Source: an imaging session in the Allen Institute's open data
# A visual cortex neuron that bursts when the mouse starts or brakes, and fires far less during zebra noise

A neuron near the top of a mouse's primary visual cortex was followed for 65 minutes while the animal watched films, drifting stripes and a moving pattern called zebra noise. It had no clear preferred stripe direction and no film scene that reliably made it fire. Its timing followed the mouse's movements. Two thirds of its large bursts began just as the animal set off running or braked.

Vision still mattered. During films and gratings, 52 of 317 brakings came with a calcium event in the cell. During zebra noise, 1 of 185 did, although the mouse ran just as much. Movement seems to have set when this neuron fired, and the screen how likely movement was to make it fire. This is one cell in one mouse, so it shows what such a neuron can do and says nothing about how many do it.

## The cell and the experiment

Pyramidal neurons in layer 2/3 of primary visual cortex (V1) combine visual input from deeper layers with input from other cortical areas and the thalamus, under the control of local inhibitory cells. The shallowest are the hardest to drive with simple patterns. In anaesthetised mice, 46% of neurons at 150 µm depth responded to gratings, against 89% at 350 µm (O'Herron et al., 2020, eNeuro). The cell body targeted here lay shallower still, at about 124 µm, which suggests upper layer 2.

The mouse was a 15-week-old wild-type male. Viruses designed to label a sparse set of excitatory neurons in left V1 delivered a green glutamate sensor and the red calcium sensor RCaMP3. A SLAP2 two-photon microscope scanned one neuron's cell body and dendrites about 60 times a second. Only one fluorescence trace is available, and it does not name its source. Its large, abrupt, slowly decaying signals fit calcium in the cell body, and I treat it as such. The dendritic inputs cannot be examined here.

The mouse was head-fixed on a running disc and had no task. Its running did not control the screen. Three clips from the film Touch of Evil, shuffled versions of them, and five minutes of zebra noise (irregular, shifting black and white stripes) were each shown five times. Between them came full-screen, full-contrast gratings drifting for two seconds in one of eight directions, 20 times each. A light sensor on the screen and the microscope's timing pulses put stimulus, wheel and cell on one clock.

This mouse was a keen runner. It ran 63% of the time, in short bouts at roughly 60 cm/s (speeds assume a standard disc). It started from rest 237 times and braked sharply 503 times, 304 of them to a full stop.

## 1. The cell is mostly quiet, and a few bursts carry half its signal

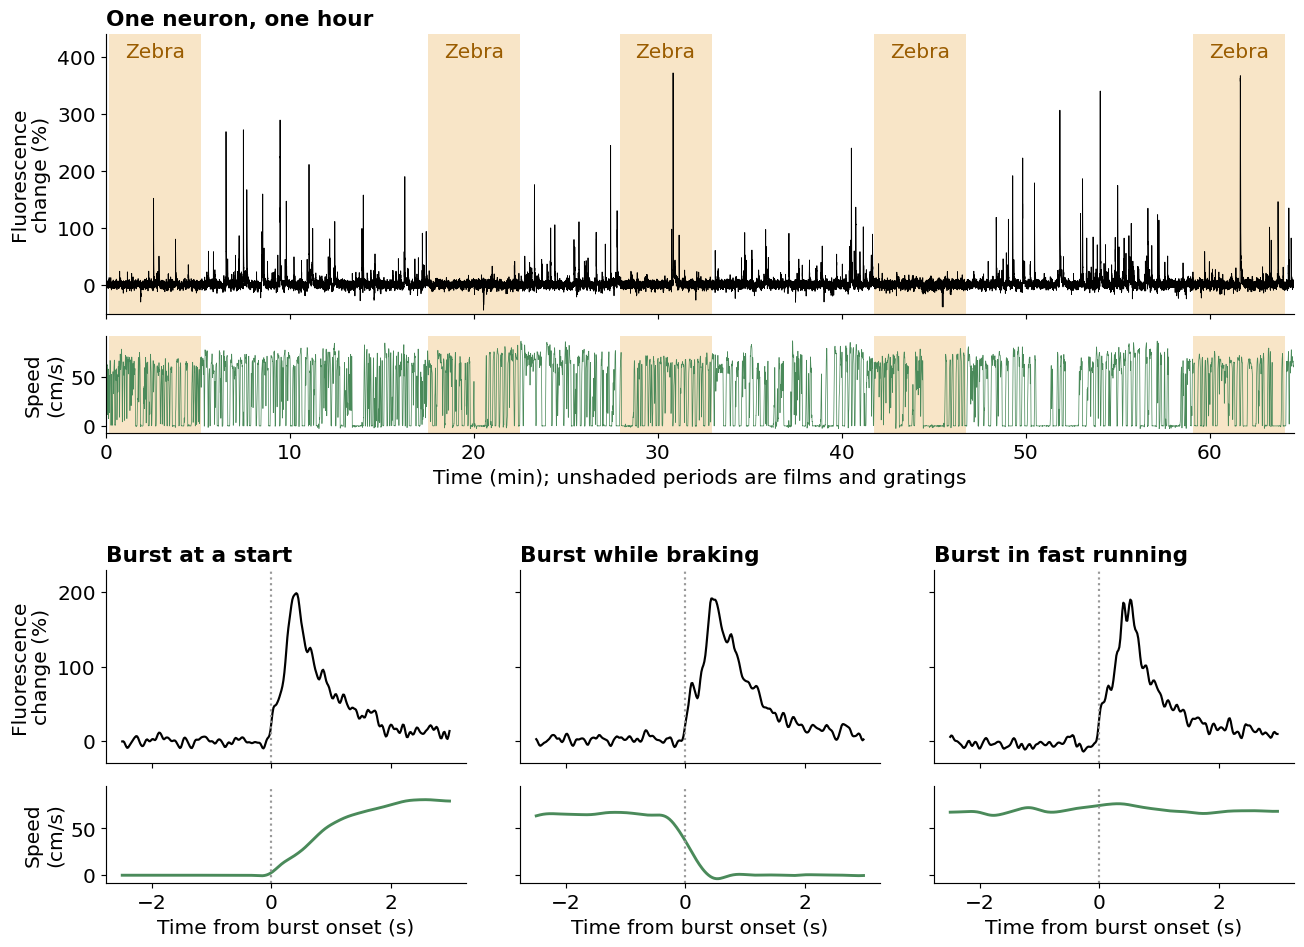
The neuron produced 168 calcium events, meaning rises of at least 30% above resting fluorescence. That is 2.6 per minute. Its signal was above that level for only 3% of the session, and it once went six minutes without an event.

The median event was a 55% rise and the largest about 370%. I call the 39 events that more than doubled the fluorescence bursts. They made up 23% of events but half of the summed event height. Small events reached their peak in about 0.2 s. The eleven largest climbed for about half a second, often in visible steps. Events typically fell to half height in a third of a second.

RCaMP3 signals grow with the number of action potentials (Yokoyama et al., 2024, Nature Methods). The stepped rises therefore probably reflect runs of spikes lasting several hundred milliseconds. Spikes were not recorded, and single ones may well have been missed. The neuron seems to sit below threshold most of the time and to fire hard on the rare occasions when it is pushed well past it.

## 2. Bursts mark the moments when running starts or breaks off

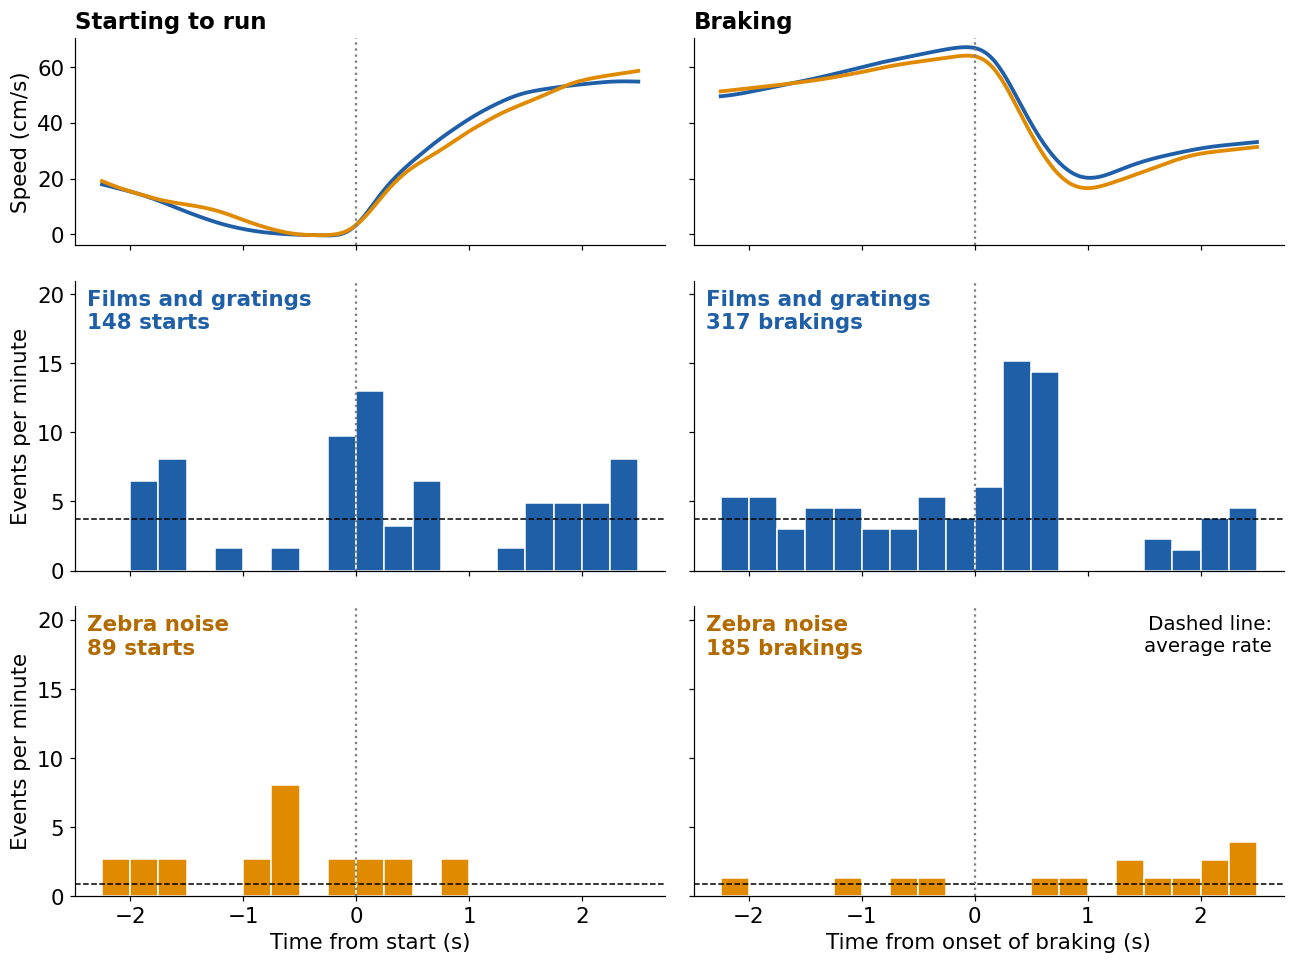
The one-second windows around starts and brakings, from a quarter of a second before to three quarters after, covered 19% of the session. They held 76 of the 168 events and 26 of the 39 bursts. Chance would put about 32 events and 7 bursts there, and none of thousands of time-shifted comparisons matched the real counts. The window was chosen after seeing the data, but a full second on either side still held twice the expected number of bursts. The excess appeared in both halves of the session, more strongly in the second.

Braking gave the sharpest timing. During films and gratings the cell produced 4.2 events per minute just before the mouse slowed. From 0.2 to 0.7 s after slowing began, the rate was 15.8 per minute. From 0.8 to 1.8 s it was only 0.7, about the resting level. The typical event began 0.43 s into braking, while the wheel was still losing speed. At starts, the typical event came about 0.2 s after the wheel first moved, and most bursts began within 0.1 s of that moment. The cell therefore mostly accompanied or followed the movement.

It was an unreliable reporter. Even during films and gratings, only 14% of starts and 16% of brakings came with an event. Hard braking was not clearly more effective than gentler braking, but the speed beforehand mattered: 23% of brakings from top speed came with an event, against 12% of the rest. Speed was not the whole story, since brakings held about two and a half times as many events as steady running at the same speeds.

Speeding up and slowing down are opposite changes, so the cell probably responds to something they share. That could be a shift of posture, a jolt of arousal or a rapid eye movement. Eye movements are an attractive guess. They drive responses in many mouse V1 neurons even in front of a grey screen, through input from the pulvinar nucleus of the thalamus (Miura and Scanziani, 2022, Nature). An eye movement that accompanied only some changes of gait would also explain the many failures. No eye record was available to test this.

## 3. In steady running, only the top speeds recruit the cell

Away from starts and brakings, ordinary running did little. During films and gratings the neuron produced 0.8 events per minute when the mouse stood still and 1.6 at speeds below about 70 cm/s. Above that speed, in the fastest fifth of running, the rate was 7.8 per minute. This was not simply because fast running fell in generally active stretches. Compared with slightly slower running in the same minute, top speeds held 43 events where about 27 were expected.

The events of steady running were mostly small. Only 6 of 70 were bursts, against 26 of 76 at starts and brakings. Sustained effort and sudden change thus had different effects on the same cell.

A likely explanation is a drive that grows with speed or arousal and reaches spike threshold only near its maximum. Starts and brakings would add a brief, stronger push. The result is a poor speedometer. Fluorescence and speed were almost uncorrelated over the session (r = 0.02). Given one second of running and one of rest, the cell's signal picked out the running second only 59% of the time, where guessing gives 50%.

## 4. Zebra noise removes most of the movement-related firing

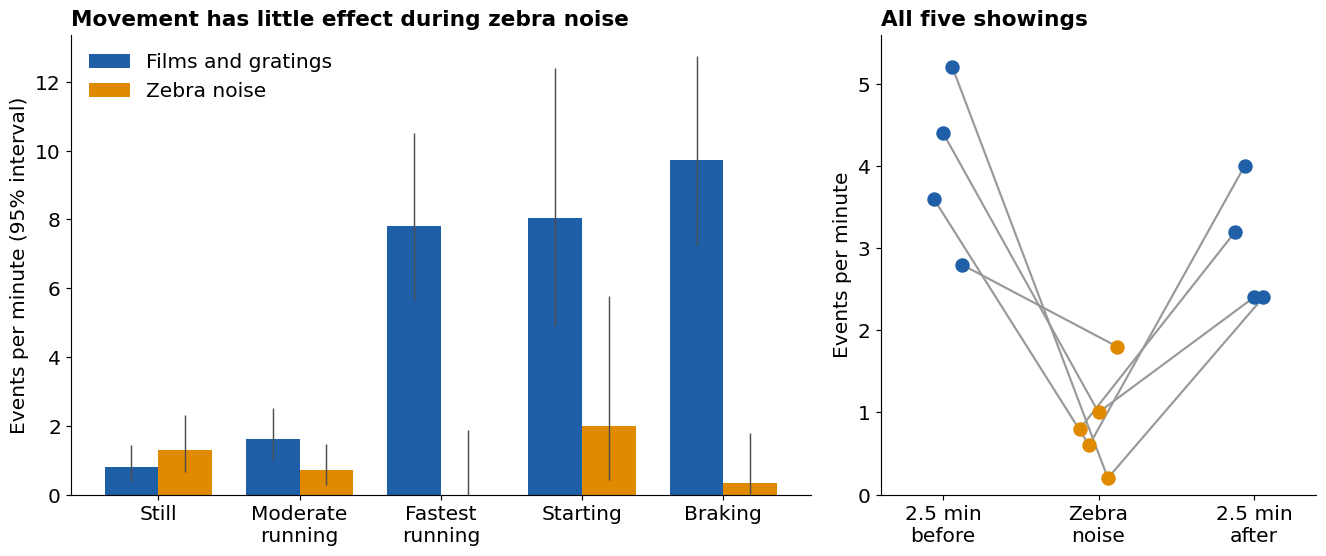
The neuron produced 0.9 events per minute during zebra noise and 3.7 during everything else, a fall of 76%. Each of the five showings was quieter than the minutes around it. Sliding the stimulus schedule along the recording never produced so few events. The quiet did not need minutes to build up: the first 30 s of the five showings held one event, where the mouse's movements predicted seven.

The loss fell on the moving animal. With the mouse still, the rates were nearly equal: 1.3 per minute during zebra noise and 1.2 otherwise, counting the moments just before starts. With the mouse running they were 0.6 and 5.1. Running thus multiplied the rate by about four during films and gratings (95% interval 2.7 to 7.4). During zebra noise the factor was about 0.5 (0.1 to 1.1). The braking response all but vanished, and two minutes of top-speed running yielded no event.

Differences in running do not explain this. The mouse ran 64% of the time during zebra noise and 63% otherwise, and its starts and brakings had nearly the same speed profiles. It did spend less time at top speed, 9% against 16%. Allowing for that, the cell should have produced 81 events during zebra noise, and it produced 22. Among brakings from top speed, none of 41 came with an event during zebra noise, against 30 of 130 otherwise.

On held-out stretches of the session, the state of movement predicted events about twice as well as the presence of zebra noise did (0.47 against 0.23 bits per event). The two together did better (0.66). Letting the effect of movement depend on the screen did a little better again (0.74).

Two observations complicate the picture. First, firing around starts was not abolished. During zebra noise 8% of starts had an event within a second on either side, against 16% otherwise, a difference that could be chance (p = 0.13). The two largest bursts of the whole session were among these events. Both began with the mouse still, about 0.7 s before it set off. The cell could therefore still fire at full strength, and it could occasionally lead a movement. Second, the six-minute silence outlasted one zebra showing by more than a minute, so slower changes of state may contribute.

One plausible mechanism is inhibition recruited by the pattern. In mouse V1, somatostatin interneurons prefer high contrast, whereas the VIP interneurons that restrain them are suppressed by it. Many layer 2/3 pyramidal cells also prefer low contrast (Millman et al., 2020, eLife). The effect of running on somatostatin cells itself depends on the screen: running excites them during visual stimulation but hardly at all in darkness (Pakan et al., 2016, eLife). If zebra noise and running together drove these cells hard, their inhibition could cancel this neuron's movement-related input just when it arrived. That is a guess, since no interneuron was recorded. Size and contrast alone are also not enough. While the mouse ran in front of the brief full-screen, full-contrast gratings, the cell produced 3.2 events per minute, five times its rate during running in zebra noise.

## 5. The cell fires more after a grating than during it

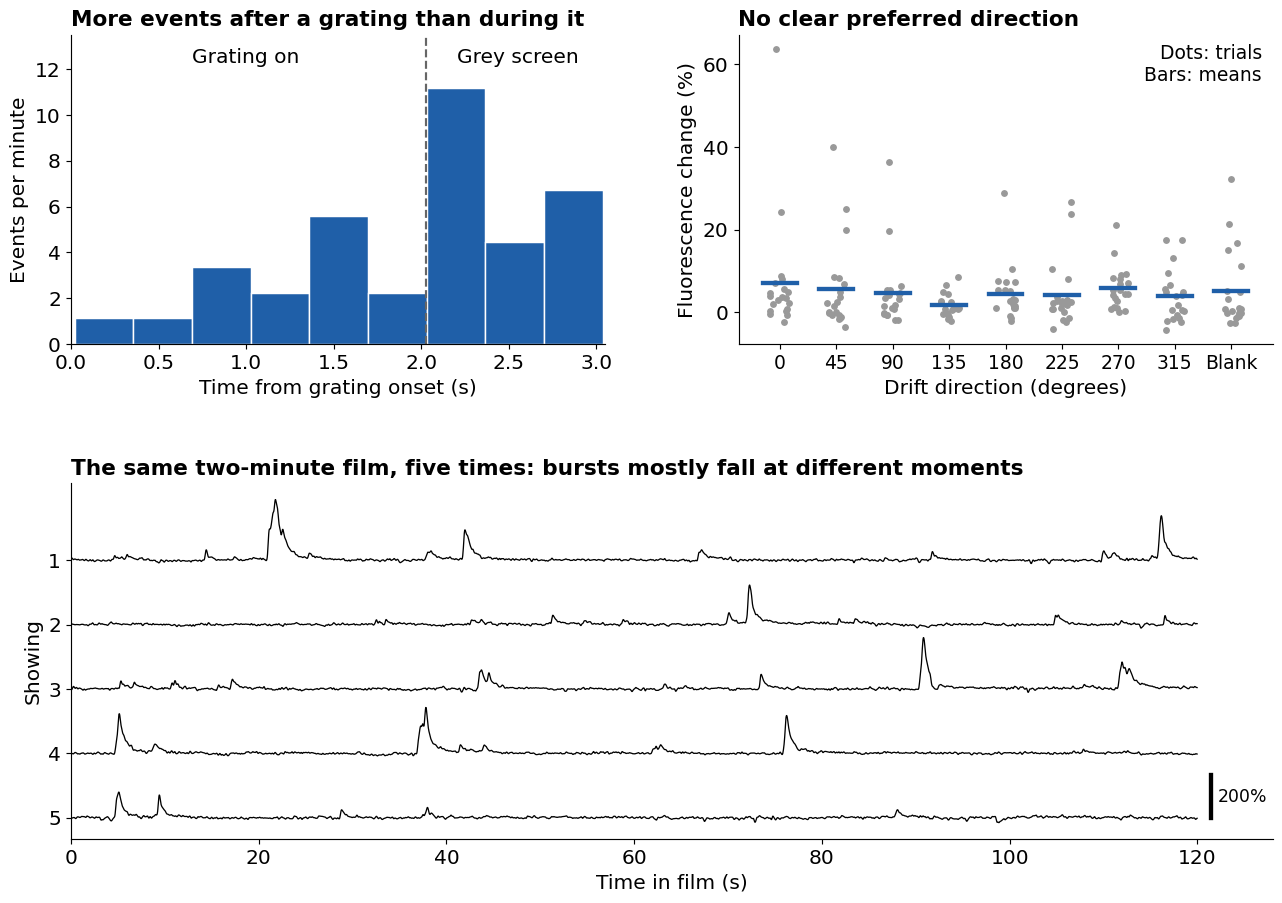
Only 14 of 160 gratings came with an event, and no direction produced one on more than a fifth of its trials. The average signal did not differ reliably between directions (p = 0.18), or between gratings and a blank screen.

The cell produced 2.6 events per minute while a grating was on and 7.8 in the second of grey that followed. About half of those later events began within 0.35 s of the grating's end. The mouse's own movements shared this rhythm. It often braked just as a grating appeared or vanished, and it ran fastest during the grey. With its movements allowed for, gratings held about 15 of the events in these trials where 20 were expected. That remainder is borderline (p about 0.05), and it was no longer reliable when only larger events were counted.

Any real difference looks more like a response to the grating's disappearance than like inhibition during it. For the same movements, gratings held as many events as the films would predict, and the grey after them nearly twice as many. About 70% of the later events followed three neighbouring drift directions, a further hint of a visual origin (p = 0.02, one of many comparisons). But the second after a blank trial held events about as often (2 in 20 trials), and such small counts cannot settle the matter. Responses to the end of visual motion are known in mouse V1, where a grating that suddenly stops excites neurons, especially during running (Muzzu and Saleem, 2021, Cell Reports).

A little direction information may remain in the time course of the signal. It identified the direction on about 18% of held-out trials, against 12.5% by chance, with a range of 12 to 23% depending on how it was read. Wheel speed alone scored 16 to 19%, however, so even this small amount need not be visual.

## 6. Films allow firing but do not set its timing

The neuron was active during the intact films, with 62 events in 15 minutes, but it did not repeat itself. The correlation between two showings of the same film averaged 0.01, no better than chance (p = 0.23). Events fell within a quarter of a second of the same film moment in two showings 4 times, and chance predicts 4.3. Shuffled films and zebra noise gave correlations just as close to zero.

There are hints of a weak visual drive underneath. With the large events discounted, the correlation between showings of the films rose to 0.05, at the edge of significance. Intact films also held 19 bursts against 9 for shuffled ones (p about 0.1), although their overall event rates were similar, at 4.1 and 3.0 per minute. Neither hint is firm.

The cell may prefer a feature that these stimuli lacked, or its receptive field may have been poorly covered by the screen. Shifts of gaze would also have changed what it saw on each showing. For the stimuli used here, a downstream neuron would learn almost nothing from this cell about which scene was playing.

## What else could explain it

Brain motion is the obvious worry when signals appear at starts and stops. The trace does carry a small ripple near 8 Hz during fast running, probably from footfalls. But resting fluorescence differed by only about 1% between running and standing, against rises of over 100% in bursts. Fewer than ten downward deflections met the criterion that 168 upward ones met. Bursts decayed at the same pace whether or not they came with a change of gait, with half-times of 0.37 and 0.40 s. Most tellingly, matching brakings during zebra noise produced almost nothing.

Fading of the sensor does not explain the pattern either. Resting brightness fell by 40% over the hour, yet the event rate outside zebra noise was 3.5 per minute in the first half and 3.9 in the second, and event sizes were unchanged. Zebra noise lowered the rate whether the event threshold was set at 20% or 100%. Light from surrounding tissue could not be measured. With sparse labelling it is unlikely to produce signals this large, though it could account for the faint visual hints.

Arousal remains a real alternative. Zebra noise may have changed the mouse's alertness, pupil size or eye movements in ways the wheel does not show, and the lower share of top-speed running points that way. The screen would then be acting on the cell through the animal's state.

## What the cell suggests

Running is usually described as turning up visual responses in V1. In this shallow neuron the roles look reversed: movement supplied much of the timing, and the size of its effect depended on what was on the screen. A standard test with gratings and repeated films would have classed it as unresponsive, and a correlation with speed would have classed it as indifferent to running. Both would have missed its main behaviour.

The glutamate sensor in its dendrites could tell the explanations apart. If excitatory input still arrives at each braking during zebra noise while the cell body stays silent, the block is local and probably inhibitory. If that input disappears, the change lies upstream, in other neurons or in what the mouse is doing.

